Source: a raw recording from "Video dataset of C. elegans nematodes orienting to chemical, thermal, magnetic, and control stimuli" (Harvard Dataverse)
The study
The authors film groups of worms on agar in chemical, thermal or magnetic gradients and in matching controls, and track body centroids to compare migration strategies.

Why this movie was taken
It is one of many repeat assays, a control for the chemotaxis and thermotaxis tests with no stimulus applied. Nominally 20-30 wild-type (N2) day-1 adults are placed together in a droplet at the centre of a 10 cm agar square; they can crawl away only once it is absorbed, at an unrecorded time. Single low-magnification greyscale USB-microscope view, no fluorescent marker and no track overlay. Worms are small bright curves; they merge when clumped and may leave or re-enter view. Only the central ~36 mm is seen (roughly 56 µm/pixel, inferred). 360 frames, 5 s apart, about 30 min (inferred; no printed clock), so body undulations are not resolved. Blurred-background subtraction and 70% dimming of the static background also dim worms that stay put for nearly the whole movie and leave dark halos around clumps. Grid lines and other fixed marks are taken as plate features, reflections or pen marks of unknown meaning.

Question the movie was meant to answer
Without an applied stimulus, how do worms move from the release point over time, and is any direction favoured?

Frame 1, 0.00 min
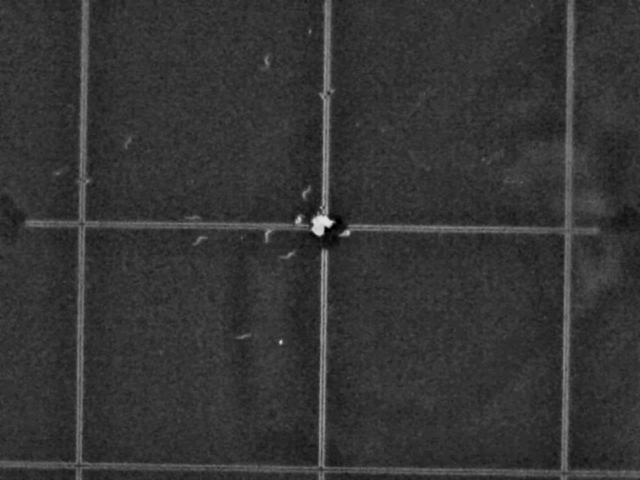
The system is a group of young adult *C. elegans*, each about 1 mm long, leaving a common release point on bare agar. A worm crawls on its side by passing dorsoventral bends along the body, driven by alternating contraction of its body-wall muscles while surface tension holds it to the agar. In other work, off-food worms first search locally, with frequent reversals and sharp omega turns, then over many minutes shift to longer runs. Sensory neurons such as AWC, ASE and AFD bias these turns and runs when a chemical or thermal gradient exists. With no applied stimulus, this control asks how far and in which directions the worms spread on their own.

Dispersal has already begun. Many worms probably remain in the dense central clump, held by leftover liquid or by contact with one another, though merged bodies cannot be counted. Roughly ten others lie free on the agar in the shallow bends typical of crawling. The farthest is about 15 mm out, which at typical speeds of 0.1–0.2 mm/s takes at least a minute or two, so the first escapes preceded filming. Nearly all the clear escapees are on the left side of the plate. That could reflect chance, uneven drying of the droplet or an uncontrolled cue, and one frame cannot show a directional preference.

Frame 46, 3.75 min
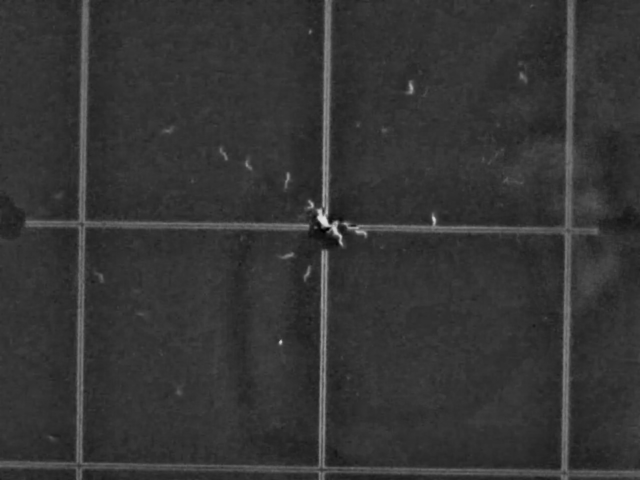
The worms are leaving the release point a few at a time rather than in one burst. The clump stays compact for the first minute or so, with single bodies peeling from its edge. By now it has loosened into a smaller, ragged group with separate worms visible at its margin. Probably the last of the liquid is being absorbed, so capillary forces no longer bundle the bodies and each worm can gain traction on the agar.

Departures now go many ways: worms crossed the agar below the clump on both sides, several moved out to the upper right, and a loose file currently extends to the upper left. Between about 2 and 3 min the right half held nearly as many free worms as the left. This weakens the early leftward bias and suggests it partly reflected which worms escaped first, although few lie to the lower right at this moment. The number of free worms stays modest, probably because early escapees leave view as others emerge.

One worm just below left of the clump has not travelled at all, though its posture shifts slightly; it may be quiescent or injured.

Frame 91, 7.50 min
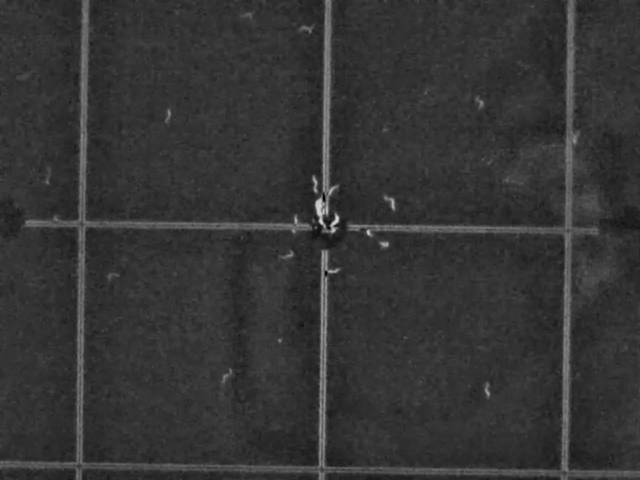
The clump is still shedding worms in small groups, and it changes shape as it loosens. It draws out toward the upper left from about 5 min, and from about 6.25 min most of its mass lies 0.8–1 mm above the centre of the release spot, roughly half a millimetre beyond where it began. By 7.50 min it opens into separable bodies there, with a new set of worms close by to the left, right and below. A residual water film probably still binds them: N2 adults aggregate only weakly in other work, so social clumping is a less likely explanation.

Escapees already turn back rather than simply leaving. One in the upper right stays within about 1–2 mm for roughly a minute before moving off, and two in the lower right bend sharply and linger within a few millimetres until about 5.5 min, as reversals or sharp turns would produce.

Free worms occupy all four quadrants, now including the lower right, though the upper half has held two to three times more since about 3.75 min. The clump's upward lean could produce that bias without any cue.

The non-travelling worm stays in place, but one end seems to flex, hinting that it is alive.

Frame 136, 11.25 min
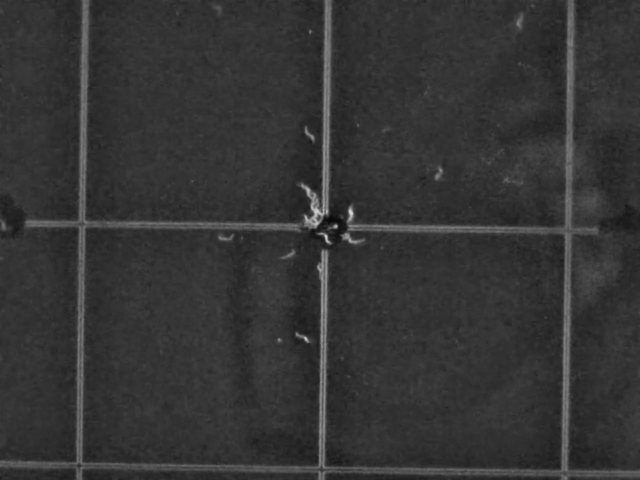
The release group is loosening into separate animals, yet many still linger around the original spot. At 8.17 min bodies again lie across the spot itself, but from 8.75 min the dense mass re-forms along its upper-left edge and mostly stays there. From 10 to 11.25 min worms spread around the spot's edge, and the dense mass gives way to a braid of overlapping bodies to the upper left, with several single worms elsewhere. They are probably no longer trapped by a shared drop, though thin water films may still hold neighbours together. Tightly looped bodies near the spot, as at about 9.4 min, suggest that sharp turns also help to keep worms nearby.

Escapees keep leaving into the upper left and upper right about equally, while the lower half holds only occasional worms, roughly a quarter as many. The upper bias therefore continues. A crowd that sits on the upper edge of the spot would release worms upward without any cue, and with so few animals this is not evidence of a preference.

The non-travelling worm remains in place, with no clear locomotion.

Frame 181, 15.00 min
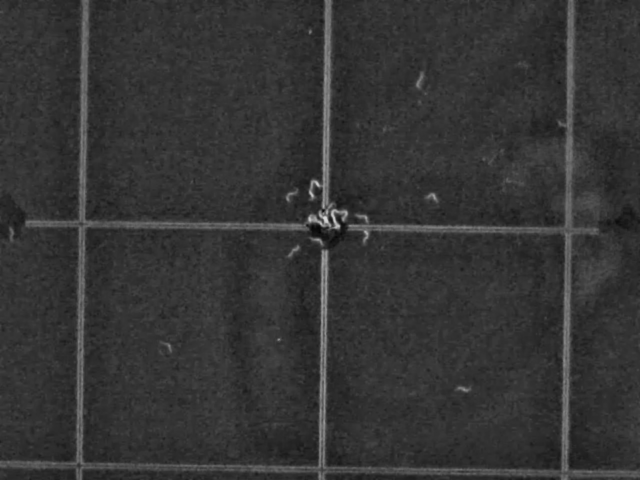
The worms around the release point now scatter and regroup rather than simply draining away. By 12.50 min the group opened into separate bodies around the spot, but many overlapped there again at 13.17 min. They spread a few millimetres by 13.75 min, and at 15.00 min another tangle of sharply bent bodies lies across the spot's upper edge. The crowd is therefore not steadily shrinking. Worms trapped in a drop could not open out so freely, so some probably turn back. A moist film or residue from the droplet might also slow or retain returning worms.

Free worms now show one way of staying near home: steady curving. In the lower right one apparent worm crawls a wide clockwise circle, about 6–7 mm across, at roughly 0.25 mm/s from 13.4 min, and is well into a second by 15.00 min. Another, right of the spot, turns a clockwise circle only about 3 mm across, and one far to the lower left arcs out of view and back. Repeated sightings in the lower right are thus largely one circling animal. The upper half still holds about twice as many free worms as the lower.

The non-travelling worm creeps about 0.4 mm toward the spot after 13 min and tilts, supporting weak movement or displacement by passing neighbours.

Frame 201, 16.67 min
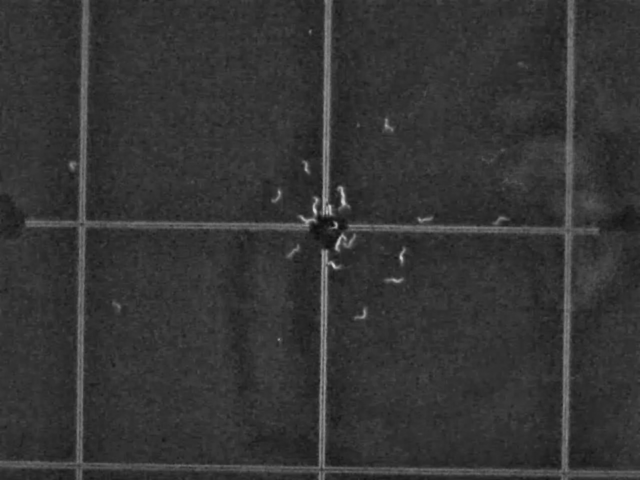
The release group has broken up again, and this time almost every body lies separate. The tangle on the spot's upper edge opens by 15.25 min, and bodies keep peeling away until at 16.67 min single worms ring a nearly empty spot. One short curved body remains inside it and appears there repeatedly, perhaps a slow worm. Liquid trapping therefore probably explains little of the present crowding.

The worms come back in at least two ways. In the lower right, the worm already circling there apparently completes another clockwise loop and curves inward at about 0.25 mm/s with no stop. Nearby, another heads outward until about 16.3 min and then turns straight back, as a reversal or sharp turn would do. A third worm enters from the left edge near 16.09 min, crawls inward and is curving upward by 16.67 min. All fit off-food local search, with no directional cue needed.

Free worms surround the release point, favouring no clear direction. The non-travelling worm keeps the position and tilt it reached at 15.00 min.

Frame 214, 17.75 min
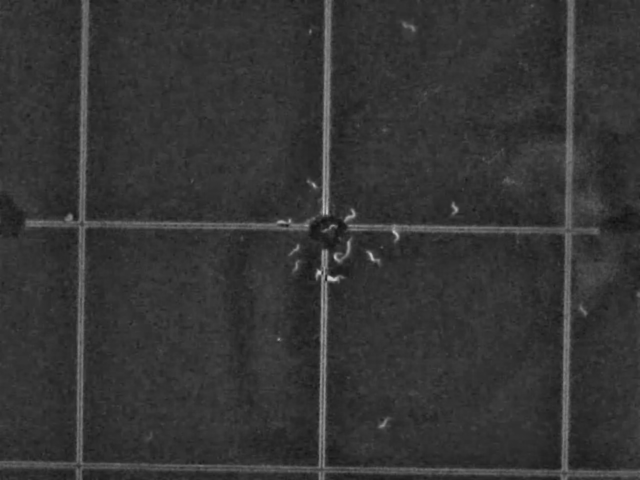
Local search continues without a net exodus: worms leave the release point, turn, and come back within about a minute. Several gather just below the spot by 17.59 min, and some 10–12 bodies still lie within a few millimetres of it at the end.

Apparent tracks show that most runs bend. One worm crawls downward at roughly 0.2–0.25 mm/s to about 12 mm from the spot, then curves right and back upward by 17.75 min, a counterclockwise arc. Right of the spot another turns steadily clockwise, a circle only about 3 mm across. A third climbs the upper right almost straight and probably leaves view near 17.5 min, just as a different worm enters beside it and shuttles sideways, probably reversing. These paths assume that each isolated body is the same worm throughout. No cue is needed to explain such turns, and no direction is clearly favoured.

The hooked body beside the spot is about two worm lengths long, so it is probably two touching animals rather than an omega turn.

The body inside the spot has held nearly one posture since about 17.0 min; it may be a second non-travelling worm or droplet residue. The original non-travelling worm stays put.

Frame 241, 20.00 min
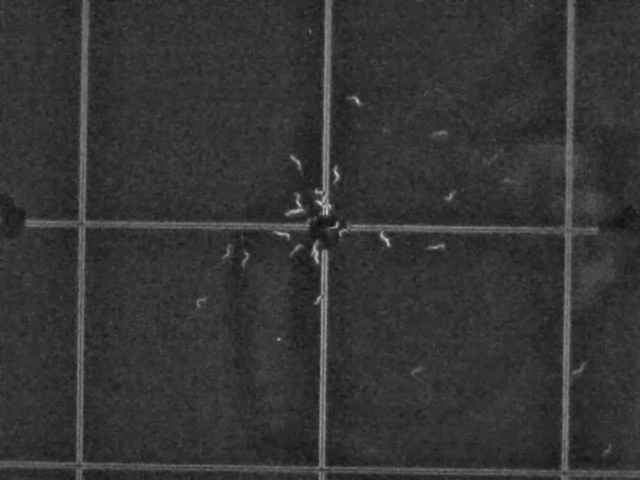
The worms keep ranging outward and curving back, so about a dozen still lie within a few millimetres of the release point even though 2 min at 0.2 mm/s could carry each beyond view. One loose group leaves below the spot: by 18.84 min two are about 10 mm out, and by 20.00 min apparent members have swung left and up, some level with the spot's lower edge. Identities are inferred, and an inward-moving worm from the left may have joined them.

Full circles are clearer still. Right of the spot one apparent worm closes a clockwise loop about 3 mm across by 18.6 min, and in the lower right another sweeps a wider clockwise loop. Such steady curving returns a worm to its starting area without any reversal, though residue at the spot could also hold worms.

Outer worms favour the lower half from about 17.8 to 19.3 min but occupy both halves by 20.00 min; the upper left beyond the crowd stays empty, too weak a pattern to show preference.

The body inside the spot has changed posture and shifted, making residue unlikely; it may be a slow worm or different visitors. The original non-travelling worm bends at one end and creeps about 0.1 mm toward the spot.

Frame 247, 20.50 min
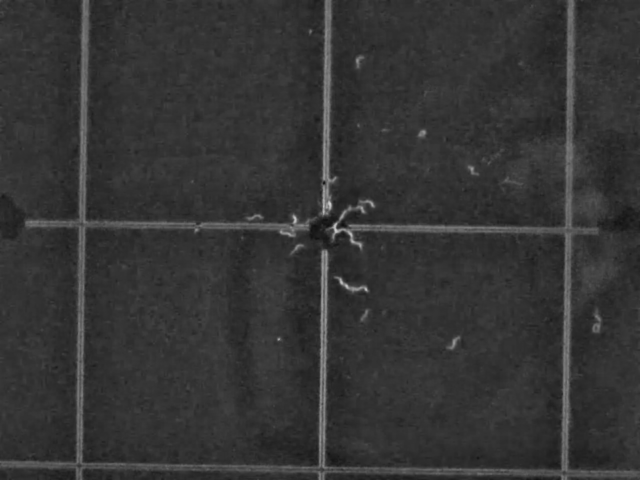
Several worms now circle at once, which helps explain why the group stays near home. One worm in the upper right crawls right, up, left, then starts down, nearly closing a counterclockwise loop about 3 mm across in 30 s. Another, right of the spot, arcs outward, down and back left on a wider clockwise path. Both move at roughly 0.25 mm/s without an obvious stop, so these are gradual turns rather than reversals. A third, also right of the spot, has begun a tight clockwise turn. Probably their dorsoventral bends are unequal, steering each run. The loops turn in opposite senses, as expected if the worms lie on opposite sides, and give no sign of a shared heading.

Other worms return to the spot from above and the left. Several now touch end to end in a branching chain along its right edge, probably through chance meetings in crowded traffic, since they regrouped within about 15 s.

Two others trail away below, the upper left beyond the crowd remains empty, and the non-travelling worm stays put.

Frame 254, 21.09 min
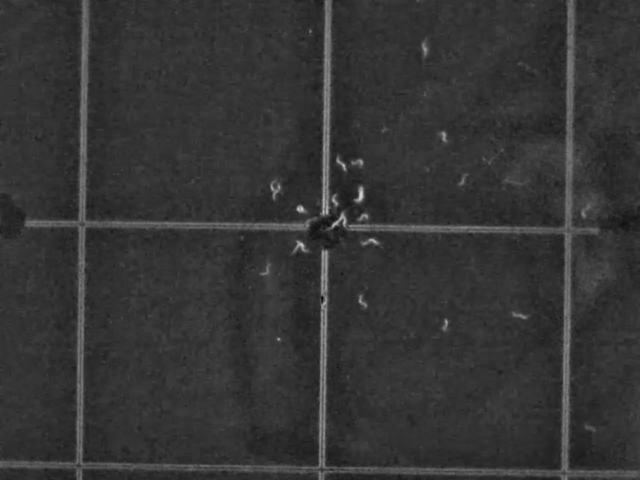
Abrupt reorientations appear beside the gradual curves, so worms are using both modes of turning expected in local search. A worm lower left of the release point apparently runs outward at about 0.25 mm/s, stalls near 20.84–20.92 min, curls tightly at 21.00 min, then heads back toward the spot. Two others above left of the spot are looped or coiled at 21.09 min. These shapes suggest omega turns, in which one side's body-wall muscles contract strongly enough to bring head toward tail, though 5 s sampling misses any preceding reversal.

In the upper right, the same looping worm continues down, right and up in the same rotational sense, beginning a second loop almost over the first and supporting a persistent steering bias. Right of the spot another worm closes a tight clockwise circle. A neighbour of the looping worm shuttles back and forth within about 2 mm.

The chain beside the spot separates within 5–10 s, confirming brief contacts. By 21.00 min another worm probably touches the non-travelling one, without visibly making it travel. Roughly ten worms remain nearby; the far upper left stays empty, without establishing preference.

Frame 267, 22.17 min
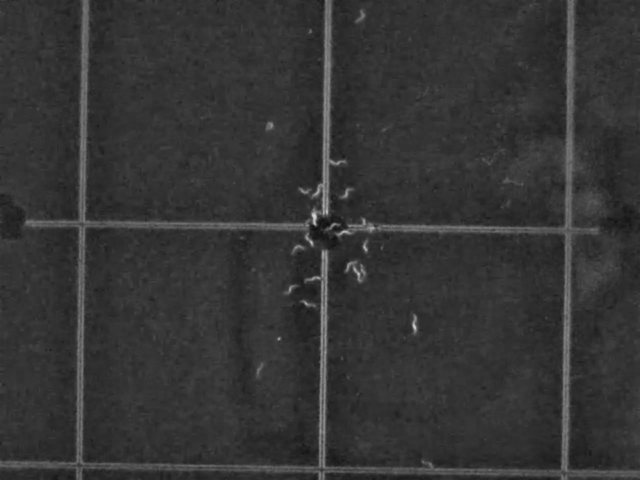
Curved outward runs are now bringing several worms home together, so the crowd at the release point rebuilds and then opens again. About a dozen bodies ring the spot at 21.67 min; by 22.00 min they are moving apart, and some 15 now lie within about 5 mm, mostly single.

In the lower right, one apparent worm heads outward, turns left and then climbs back beside the spot. Another sweeps below it and up the left side at a steady 0.2–0.25 mm/s. At least two more bend inward. These four turn clockwise. In the upper right, however, the looping worm goes on counterclockwise, closing another 3 mm circle and starting the next, each in about 45 s, while a neighbour right of the spot circles clockwise. Handedness therefore seems to belong to each worm and to last for minutes, rather than being shared by the group.

Gradual steering alone could produce these returns, but so many arriving together makes weak attraction to residue or to other worms worth considering. In other studies, off-food local search wanes over tens of minutes; no such shift is clear here.

A worm above left creeps outward and now curls tightly, possibly in an omega turn. The non-travelling worm flexes in place.

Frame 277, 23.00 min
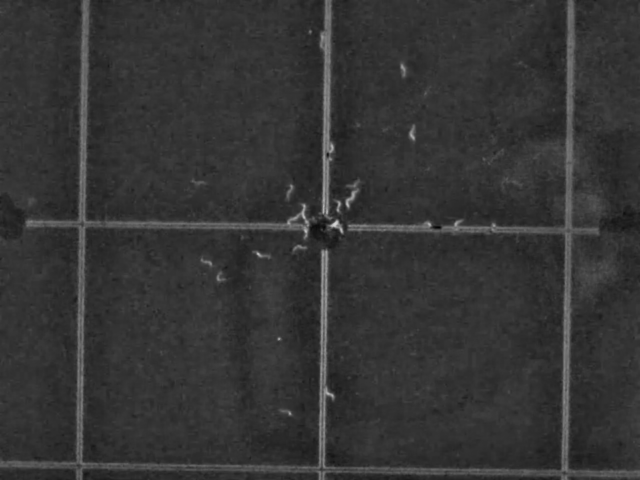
The worms are mixing curved search loops with at least one long, fairly straight run, so crowding at the release point eases without ending: roughly ten remain close by, down from about 15. Below left of the spot, one apparent worm swings up, right, down and left at about 0.2 mm/s, a clockwise loop some 4 mm across in 50 s.

The tightly curled worm above left barely advances until 22.42 min, then travels off and curves back inward counterclockwise. That supports an omega-type reorientation and weighs against a shared turning handedness.

By contrast, a worm from the lower right apparently climbs about 10 mm past the spot with little turning. Such runs would increase late in local search, but one example shows no group-wide shift, and passing the spot argues against strong attraction to it.

Another worm enters from the top and heads inward. One moves into the formerly empty upper left, while the lower right empties, so no direction is consistently favoured. The non-travelling worm stays put.

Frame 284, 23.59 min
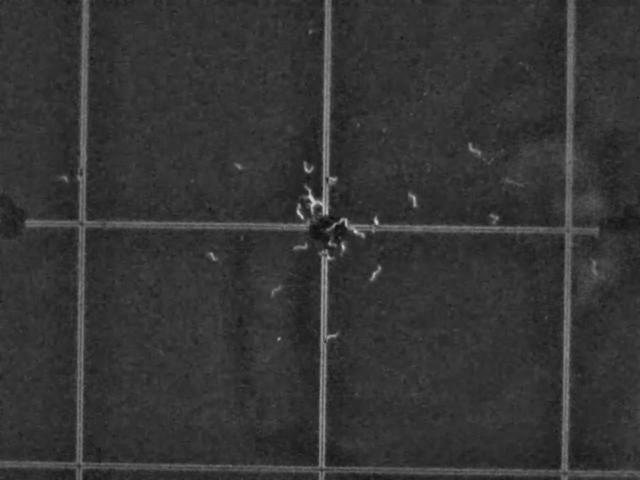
Local search now runs alongside more long, straight runs, so some worms disperse while others replenish the crowd at the release point. One apparent worm crosses the upper left almost in a straight line, covering about 7 mm in 35 s (0.2 mm/s). That is a second clear long run and hints at longer forward bouts, though two cases do not establish a group-wide shift.

Others come home: one climbs nearly 8 mm from below to the spot's lower edge, while another from below arcs up and right toward it. The worm that entered from the top crawls on inward and meets another about 7 mm from the spot near 23.2 min; the two separate within seconds, one heading right and one down toward the spot. Above them the worm that has been circling there closes another counterclockwise loop, cutting across the top edge of the view as it does. To the right, about 9 mm from the spot, one worm barely advances and contracts into a compact shape at 23.50 min, consistent with an omega turn.

About a dozen bodies lie near the spot, several newly entangled above left of it. Outward runs point several ways, favouring none. The non-travelling worm, touched by a neighbour, ends about 0.1 mm nearer the spot.

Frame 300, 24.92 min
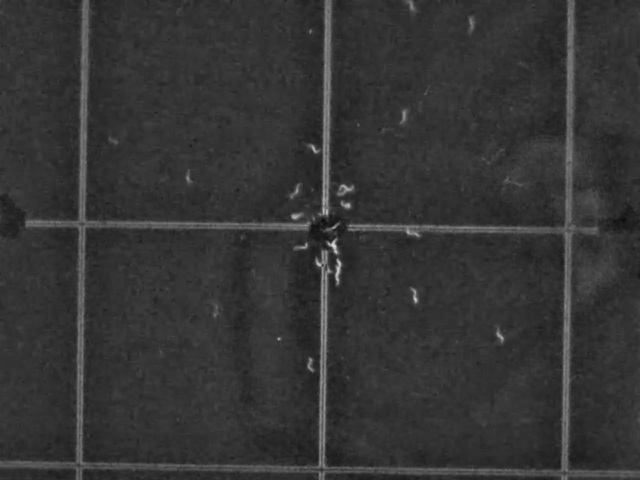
The worms' long runs are becoming easier to follow, but turns still bring others home, so dispersal stays incomplete. One apparent worm in the upper left climbs about 9 mm from 23.59 to 24.25 min, nearly straight after an initial bend. In the upper right, another body is compact at 24.00 min; it then meets a second worm, and by 24.34 min one of the two climbs away, covering about 7.5 mm almost straight by 24.92 min. Both climbs average 0.2 mm/s or slightly more. Which of the pair ran is unclear, so an omega turn setting up that run is only a possibility. With the two earlier examples, these modestly strengthen the case for search beginning to widen.

Curving persists. A different worm, which passed well to the right of the compact one seen at 23.50 min, sweeps down and inward, then makes little net progress from 24.25 to 24.50 min, as a pause or reversal would produce. A left-side worm arcs up, right and down, and the circling worm at the top of the view keeps turning counterclockwise.

About a dozen worms remain near the release point; several above it are now compact or looped, probably turning, though one loop may be two touching animals. Inward travel balances the upward runs, so no direction is clearly favoured. The non-travelling worm stays put.

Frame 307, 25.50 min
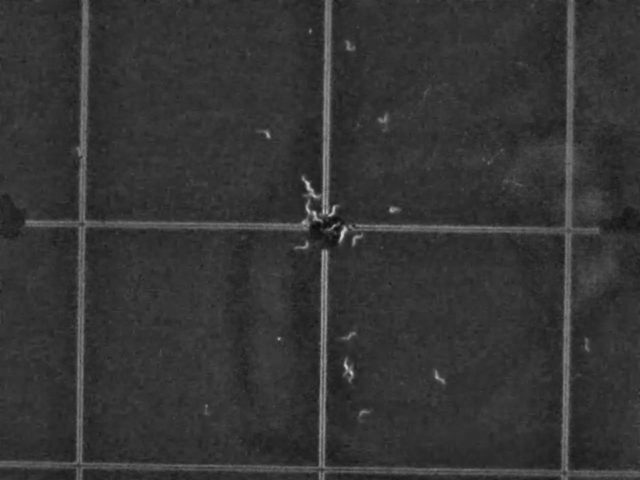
The group is still searching locally: most of the clear runs now bend, weakening the last note's case for widening search. In the lower right, one apparent worm heads outward, turns left and swings upward by 25.50 min at about 0.25 mm/s. A nearer one goes down, then left to meet other worms. On the left, a third arcs down, left and up, but farther from the release point. All three turn clockwise, yet earlier counterclockwise tracks leave shared handedness unproven. Below the spot, a worm is compact at 25.09 min, then departs down and right, as an omega-type turn would allow.

Two worms leave below the spot in contact or nearly so, covering about 5 mm in 35 s. A thin water film may couple their bodies, or they may simply share a path; earlier contacts were briefer.

Other worms come inward from the upper right, and several overlap above left of the spot. No direction is clearly favoured, and the non-travelling worm stays put despite probable contacts.

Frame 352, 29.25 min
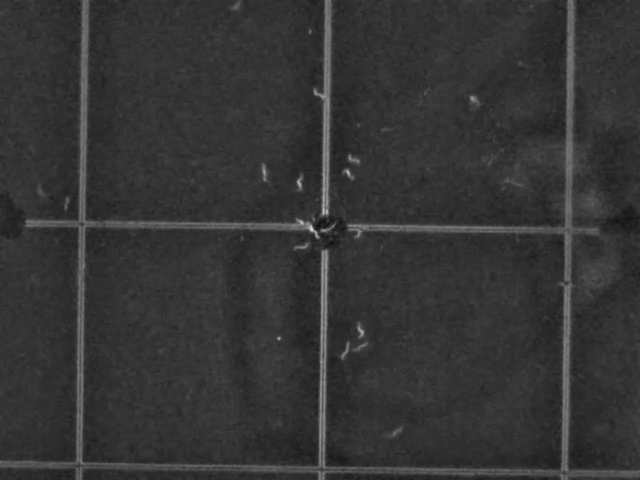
The worms are more evenly spread, yet the population has not left. Some 20 bodies remain in view throughout, while those within about 2 mm of the release point roughly halve. The crowd shifts from above the spot at 26.75 min, to below it at 27.34 min, then above again by 28.67 min, so neighbours keep exchanging rather than moving as a front.

Individual worms keep to their own steering. Above the spot the counterclockwise worm probably closes four more loops, about 3.5 mm across and some 45 s each, its circle drifting only a few millimetres. Several lower-right worms trace wider clockwise loops. Others run far: one apparent worm travels about 13 mm to the right in under 2 min, and one from the far right climbs a long gently bending path. Worms now cover about 5 mm net in 30 s, against about 3 mm early on, a modest widening rather than a clear switch.

Bent and compact bodies still appear, including a deeply folded one left of the spot at 28.00 min, which may be one turning worm or two in contact.

Worms now reach the upper left repeatedly, so its earlier emptiness was probably chance; no direction is favoured. The pair in contact below the spot is no longer evident by 26.17 min, suggesting a temporary association. The body inside the spot persists while its curvature changes, more like one slow worm than successive visitors. The non-travelling worm flexes in place.

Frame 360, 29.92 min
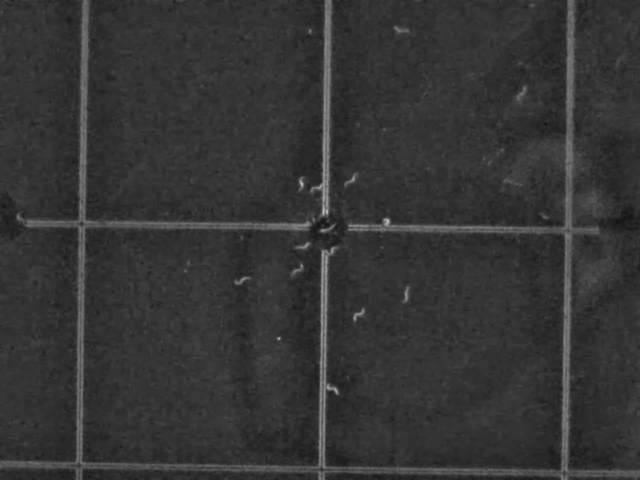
The worms end the recording still searching locally: turns keep cancelling their roughly 0.2 mm/s travel, so about 17 bodies remain in view, although straight crawling could have carried each off the plate. The tangle left of the release point crosses it and separates on the other side by 29.50 min, arguing against strong retention there.

Three worms from below move left or back toward the spot. One apparently stalls near 29.67 min, then heads right again, as a reversal or sharp turn would allow. Two others touch right of the spot at 29.59 min, separate within 5 s and travel outward. Nearby, another coils tightly by 29.92 min, consistent with an omega turn.

A worm descends about 5 mm from the upper-right edge while another climbs, so traffic runs both ways. Only about five bodies lie within 2 mm of the spot, so its thinning persists, but no clear switch to wide-ranging search or favoured direction emerges. The non-travelling worm and the body inside the spot stay put.

